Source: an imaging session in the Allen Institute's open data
# Two states of upper motor cortex, and a neuron that earns water in both

For a quarter of an hour, a mouse earned water with the activity of one neuron in its motor cortex. Such experiments are designed to watch that neuron learn. Here it showed little sign of learning, and the more interesting events took place around it.

Five other cells, nearly silent while the mouse rested, came on together as the task began. They stayed on for most of two and a half minutes, while most of the remaining cells were subdued. Then the two groups traded places. The five returned from time to time, and their return was usually followed within seconds by water. On a faster scale, rewards brought most of the recorded cells to a near halt for about a second. In this patch of cortex, slow changes of state seem to have mattered more than the signal that started each trial.

## The circuit and the task

The cells lay 125 micrometres deep in primary motor cortex, at the top of layer 2/3. Excitatory neurons in this layer combine input from sensory cortex and thalamus, excite one another, and drive the deeper neurons that send commands out of the cortex. In this 20-week-old male mouse, which sat head-fixed in a tube, they carried the calcium indicator GCaMP6s, which brightens when a cell fires. Twenty-three cells chosen by the experimenter were imaged 19 times a second, first during 3.7 minutes of rest and then during 15 minutes of the task. They are neighbours only in the sense of sharing a field 0.8 mm across.

One of them, the conditioned cell, controlled a motorised water spout. At the start of each trial the spout withdrew and a tone sounded. Whenever the cell's fluorescence exceeded a threshold, the spout stepped towards the mouth, faster for a brighter signal. Nine steps, about 6 mm, within ten seconds made water available at the next lick. After a reward, the next trial waited until the cell had been quiet for half a second. The mouse won 64 of 90 completed trials, taking a median of 4.1 seconds to bring the spout in.

Other work shows that mice can improve at this task within minutes. Across ten mice, the conditioned cell's activity roughly doubled over 40 trials, while most of its neighbours changed little (Daie and colleagues, 2026, bioRxiv preprint). How much practice the present mouse had already had is unknown.

Below, activity is given as a percentage above each cell's baseline fluorescence. A burst of the conditioned cell means a rise of at least 100% within 0.4 seconds, which presumably reflects a volley of spikes.

## Five cells trade places with the majority

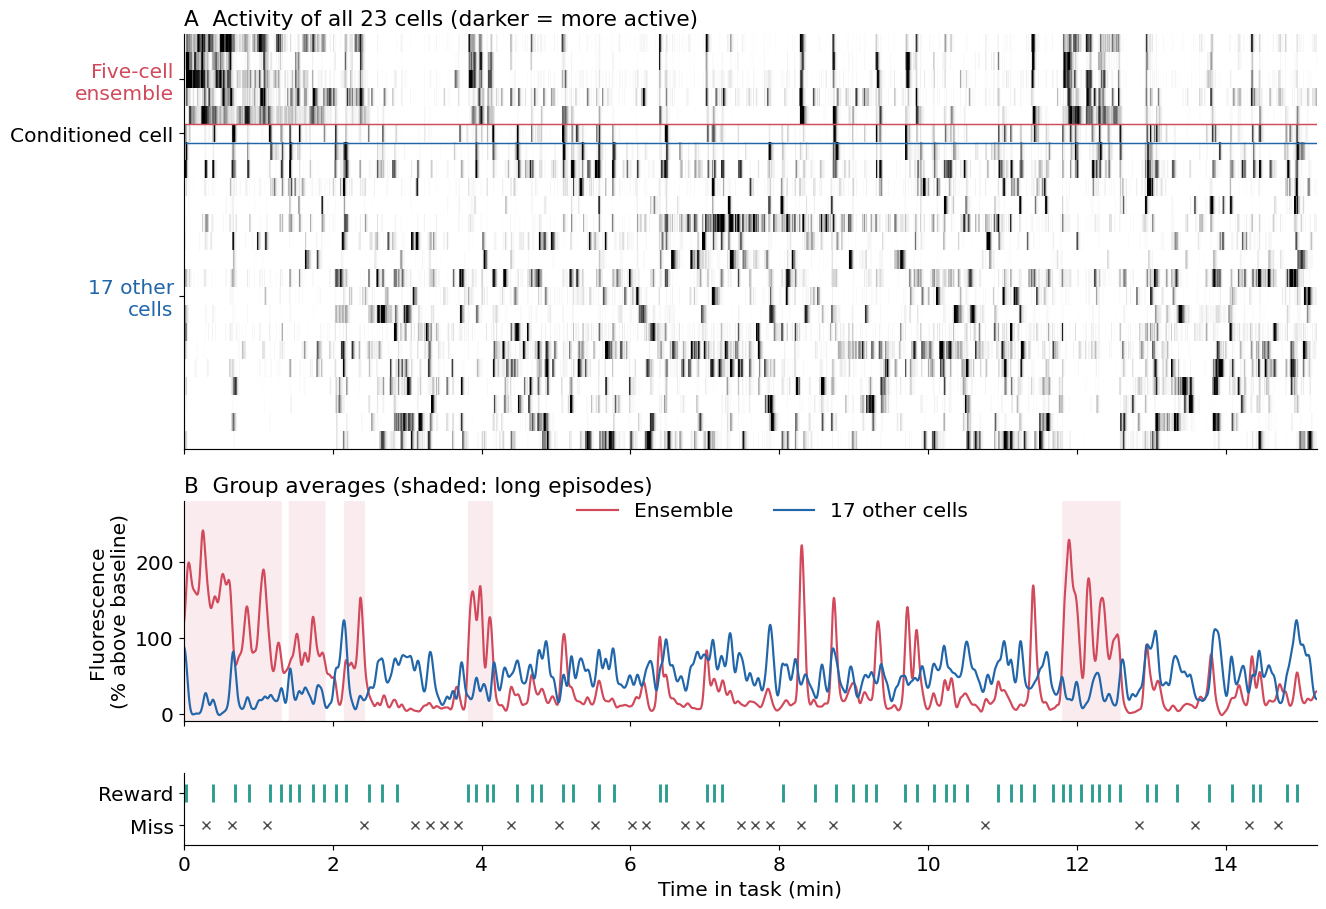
The five cells behaved as a unit, which I will call the ensemble. Their average pairwise correlation was 0.55, against 0.11 among the 17 other unconditioned cells. The ensemble was on, meaning more than about 60% above baseline, for 28% of the task and only 3% of the rest period. Most of its 19 episodes lasted a few seconds. Five lasted longer than 15 seconds: three that nearly filled the opening minutes, one of 21 seconds that began as a run of four misses ended, and one of 47 seconds near the twelfth minute.

During these long episodes the ensemble averaged 121% above baseline, compared with 18% when it was off. The other 17 cells moved the opposite way, from 53% down to 25%. Fifteen of them were less active, and nine lost more than half their activity. Chance pairings in time did not produce so large a drop (p < 0.001). It also held for the two later episodes alone (p = 0.01), so it was more than a peculiarity of the session's start. The conditioned cell was spared and went on bursting.

Licking does not explain the exchange, which was at least as strong when the tongue was not touching the spout. Nor were the five one cell measured five times, since their noise was nearly independent and any two of them often fired apart. A change of focus is an unlikely cause, because the dimmest levels of the subdued cells fell by only a few percent of baseline. What those cells lost was calcium events, which came half as often. The exchange belonged to the long episodes alone, however. During the ensemble's brief episodes, the other cells were no quieter than usual.

Motor cortex is known to change its cast of active cells with behaviour. In layer 5, movement quiets some output neurons by calming their voltage fluctuations, while noradrenaline helps to excite others (Schiemann and colleagues, 2015, Cell Reports). A similar division could be at work here, with a sustained arousal or movement signal exciting a minority while inhibition restrains the rest. The brief episodes argue against the five cells themselves suppressing their neighbours.

## The ensemble's return foretells water

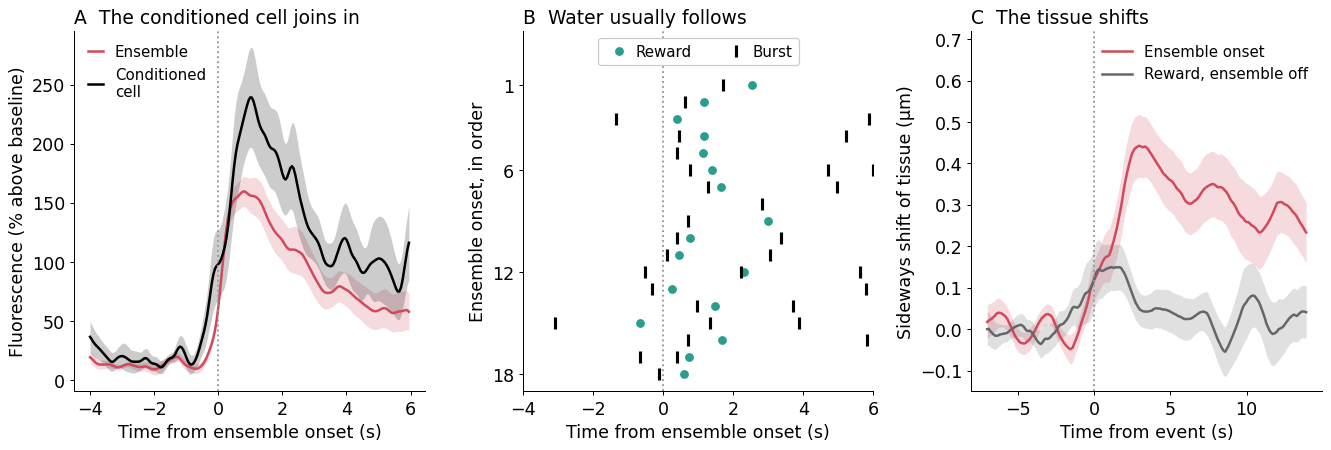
The ensemble switched on 18 times after its opening episode. In 16 cases the mouse had water within three seconds, where chance would give about four (p < 0.001). That is a favourable count, and other ways of marking an onset typically give seven in ten. The link was the conditioned cell, which burst within two seconds after 13 of the onsets, again against about four by chance. Its nearest burst came a median of half a second after the onset. The order was not fixed, however. In five cases a burst came shortly beforehand, and on average the two signals began to rise together. This looks more like a shared drive than a relay from one to the other.

The ensemble was not simply answering the reward, since it came on before the water and usually before the first lick on the spout. Nor was it required, or unique. Only a quarter of all rewards followed one of its onsets, and large surges in three other cells, the conditioned cell's closest partners, foretold water about as well. The sustained state also went with success. Water came 6.8 times a minute during the long episodes and 3.5 times a minute otherwise (p = 0.002). Trials that began with the ensemble already on were won somewhat more often, 85% against 65%, though that difference is uncertain (p = 0.08).

Something physical happened at the onsets. After 17 of the 18, the tissue slid sideways in the same direction, by 0.4 micrometres on average, and it usually moved by a fraction of a micrometre in depth too. The sideways shift had only partly relaxed ten seconds later. Rewards earned with the ensemble off left a lasting shift of just 0.05 micrometres (p = 0.001 for the difference). Motion was tracked only about once a second, too slowly to say whether cells or tissue changed first. But the movement is tiny compared with a cell body and outlasted the brief episodes, so it is unlikely to have created the signal.

It does hint that the animal had changed state. A shift of posture, or the widening of blood vessels with arousal, could displace tissue in this way. My guess is that the ensemble marks moments when the mouse rouses itself or makes a bodily effort, and that the same effort tends to fire the conditioned cell. No pupil or limb measurements were available to test this.

## The conditioned cell was ready from the start

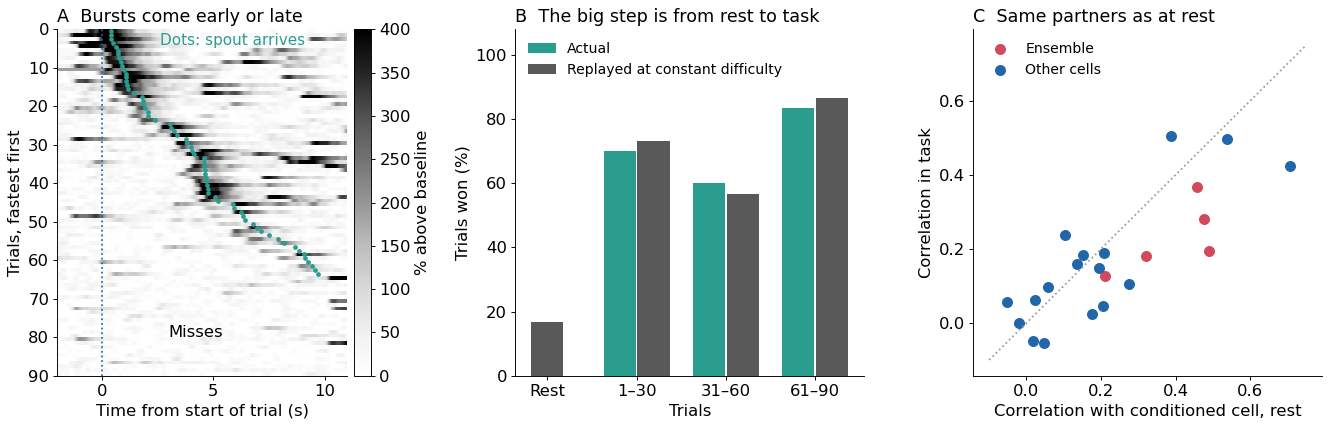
The conditioned cell won trials with single large events. It burst 94 times during the task, typically rising by nearly 300%, and in a typical win seven of the nine steps came in the last second. Fifty-nine of the 64 wins ended with the cell more than 100% above baseline. The other five were scraped together from small fluctuations, probably including measurement noise. Only three of the 26 misses contained a burst.

The cell burst 1.9 times a minute at rest and 6.2 times a minute in the task. That threefold change mattered: its resting activity, fed through the spout's rule, would have won only about 17% of trials. But the change was already there in the first two minutes, when the rate was 5.5 a minute. Across successive thirds of the session the rate was 5.5, 5.5 and 7.5, and the bursts did not grow.

The mouse won 70%, 60% and 83% of successive blocks of 30 trials. The experimenter lowered the threshold twice, by 13% in all, which partly offset a fading of the cell's baseline by about 20%. With both changes removed, the same activity would have won about 73%, 57% and 87%. A modest late improvement is possible, but the first and last blocks did not differ reliably (p = 0.36), and wins did not get faster.

The step up from rest was also shared. Six of the 22 neighbours, four of them in the ensemble, raised their rate of large events by a greater factor than the conditioned cell, while eight lowered theirs. The simplest account is that engaging in the task, or a habit from earlier sessions, supplied enough drive to this cell from the outset. With seven trials in ten already paying, there may have been little pressure to refine it.

## Bursts paid little attention to the trial clock

A well-timed controller would burst just after the tone and keep quiet when bursts are useless. This cell did so only faintly. A burst came in the first second of 15 trials, against nine expected by chance (p = 0.03). Overall, though, it burst 6.8 times a minute while the spout could be earned, and 7.3 times a minute at other times, leaving aside the two seconds after each reward. About a third of its bursts began outside the period in which the spout could be earned.

Its timing bought a little speed but almost no extra wins. Slid to arbitrary positions relative to the trials, the same activity would have won about 63 of 90, with a range of 58 to 67, compared with the actual 64. About 14 of those wins would have come within two seconds, compared with the actual 21 (p = 0.02). Success depended mainly on how often the cell burst. This suggests that the drive came largely from self-paced events in the animal, with a weak push from the start of the trial. The weakness may be partly by design, since Daie and colleagues deliberately condition cells that respond little to the trial's start.

One oddity resists this account. Ten wins, scattered through the session, were completed between 4.57 and 4.77 seconds into the trial. No logged event explains the cluster, and having noticed it after the fact, I cannot say whether it is a habitual delay or a coincidence.

## The cell kept the company it had at rest

The conditioned cell did not act alone. In the second before water, 12 of its 22 neighbours became reliably brighter, several only slightly, and one became dimmer. Together, the neighbours predicted 44% of the variance in its activity in stretches of the task set aside for testing.

These partnerships existed before the first trial. A neighbour's correlation with the conditioned cell at rest closely predicted its correlation in the task (r = 0.81 across the 22 cells). The three closest partners had correlations of 0.50, 0.50 and 0.42 in the task, and already had 0.39, 0.54 and 0.71 at rest. None of the three belonged to the ensemble. Their coupling changed little over the session, and it stayed between 0.26 and 0.35 after discounting the signal common to the whole field, so background glow is not the whole explanation.

Some of the coupling in the task may reflect the approaching spout. On 19 bursts that left the spout still, only one of the three partners clearly joined in. The resting estimate also depends on just seven bursts. Even so, the mouse appears to have earned its water by calling up an existing pattern more often. Shared input or mutual excitation could hold such a group together, and these recordings cannot separate the two.

## Water brings a one-second pause

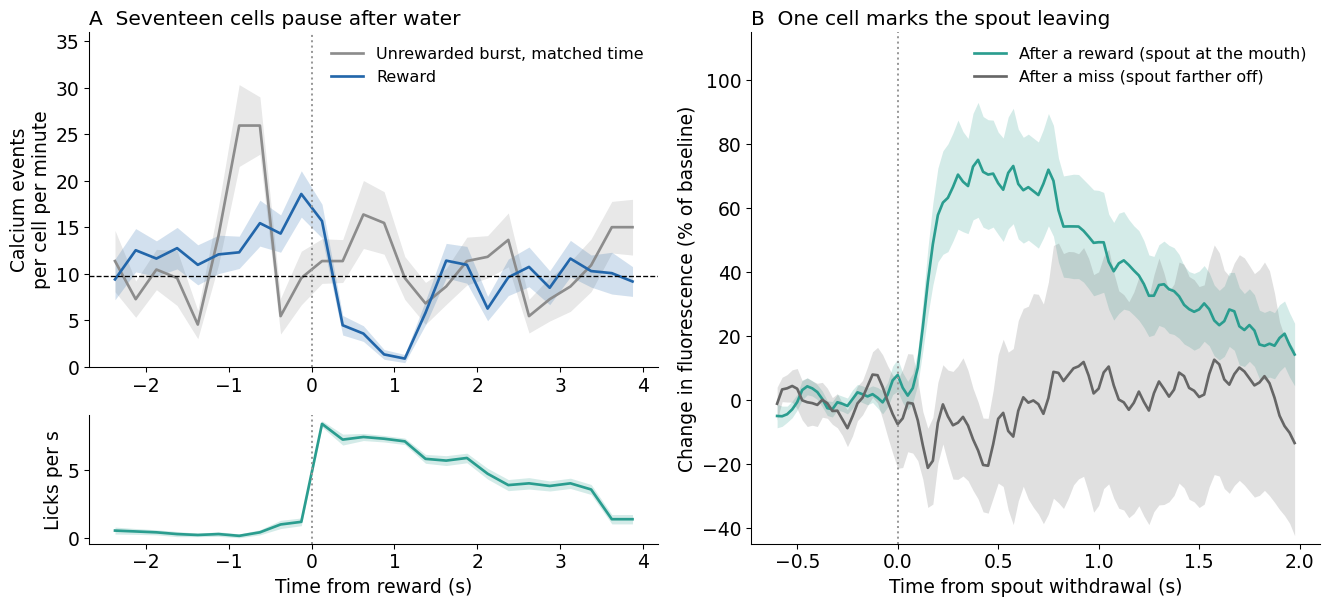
The most uniform response in the session was a silence. The 17 unconditioned cells outside the ensemble ordinarily produced 9.8 calcium events per cell per minute, counting rises of at least 50%. Between 0.5 and 1.25 seconds after water, that rate fell to 1.9, a drop of 80% (p < 0.001). All 17 fell below their own average. The conditioned cell also seldom began a burst in the two seconds after water. The ensemble was less affected, falling from 8.8 to 5.3 events a minute.

The pause was not exhaustion after the activity that won the trial. Cells that had been quiet beforehand paused just as deeply. After 31 bursts of the conditioned cell that brought no water, the rate at the matching time was 13.8. Nor did the pause last as long as drinking. Between 1.5 and 2.5 seconds the cells were back to 9.6 events a minute, while the tongue was still making five licks a second. The pause did not wear off with repetition either: the rate within it was 2.0, 2.2 and 1.6 across thirds of the session.

Reward may not be the only cause. Eighteen bouts of licking without fresh water were followed by a partial dip, to 5.8. The start of licking, or the stilling of other movements in order to drink, may account for part of the effect.

Two findings elsewhere bear on the mechanism. In the whisker region of motor cortex, layer 2/3 neurons hyperpolarise and fire less as whisking begins (Sreenivasan and colleagues, 2016, Neuron), so the onset of an action can quiet this layer. Reward also activates VIP interneurons across the cortex (Szadai and colleagues, 2022, eLife), but these are thought to release excitatory cells from inhibition, which would predict the opposite of what happened here. Brief local inhibition, or a withdrawal of excitatory input at the switch from seeking to drinking, fits better. Inhibitory cells were not recorded, so both remain guesses.

## One cell marks the spout leaving, and others keep their own time

Only four of the 23 cells responded reliably to the start of a trial. The strongest was selective for what had just happened. When the spout withdrew from the mouth after a reward, this cell brightened by 63% on average. When the spout withdrew from farther away after a miss, it showed no average rise. It was more often already active after misses, but the difference held among trials on which it started out quiet (p < 0.05). The response reached half its height in about 0.16 seconds, so it was probably under way before the tone. It was large on only 17 of 64 occasions, did not fade over the session, and had no counterpart when the spout arrived.

Touch is a plausible source, relayed by sensory cortex. In the task as Daie and colleagues describe it, the spout carries a pole that the whiskers can feel. A quick movement in reaction to the spout would look the same. Two other cells rose about 0.2 seconds after the tone, and did so similarly after wins and misses.

A handful of cells, all of them active, showed no reliable change in fluorescence at the trial's start, the spout's approach or drinking. Others changed over minutes. From about 6.4 to 11.2 minutes, one cell's mean activity rose from 22% to 93% above baseline, and afterwards it returned to 22%. A second cell roughly tripled its mean over the same span, through a run of very large events. The two may have shared a slow input, but the cause is unknown.

## What this session adds

In this mouse, upper motor cortex was organised on at least three timescales. A group of cells already coupled at rest burst together for a second or so, and one of its members moved the spout. Water was then followed by a brief, nearly general pause. Over tens of seconds, a slower state shifted activity between five cells and most of the others.

These are 23 hand-picked cells in one short session, so the proportions should not be read as a census of the layer. The slow state nevertheless carries a practical lesson. A comparison of the first two minutes with the following ten would show five cells falling quiet and many others being recruited, which could easily pass for learning. Near the twelfth minute, the opening pattern came back for 47 seconds. At least part of that apparent reorganisation was a reversible change of state.

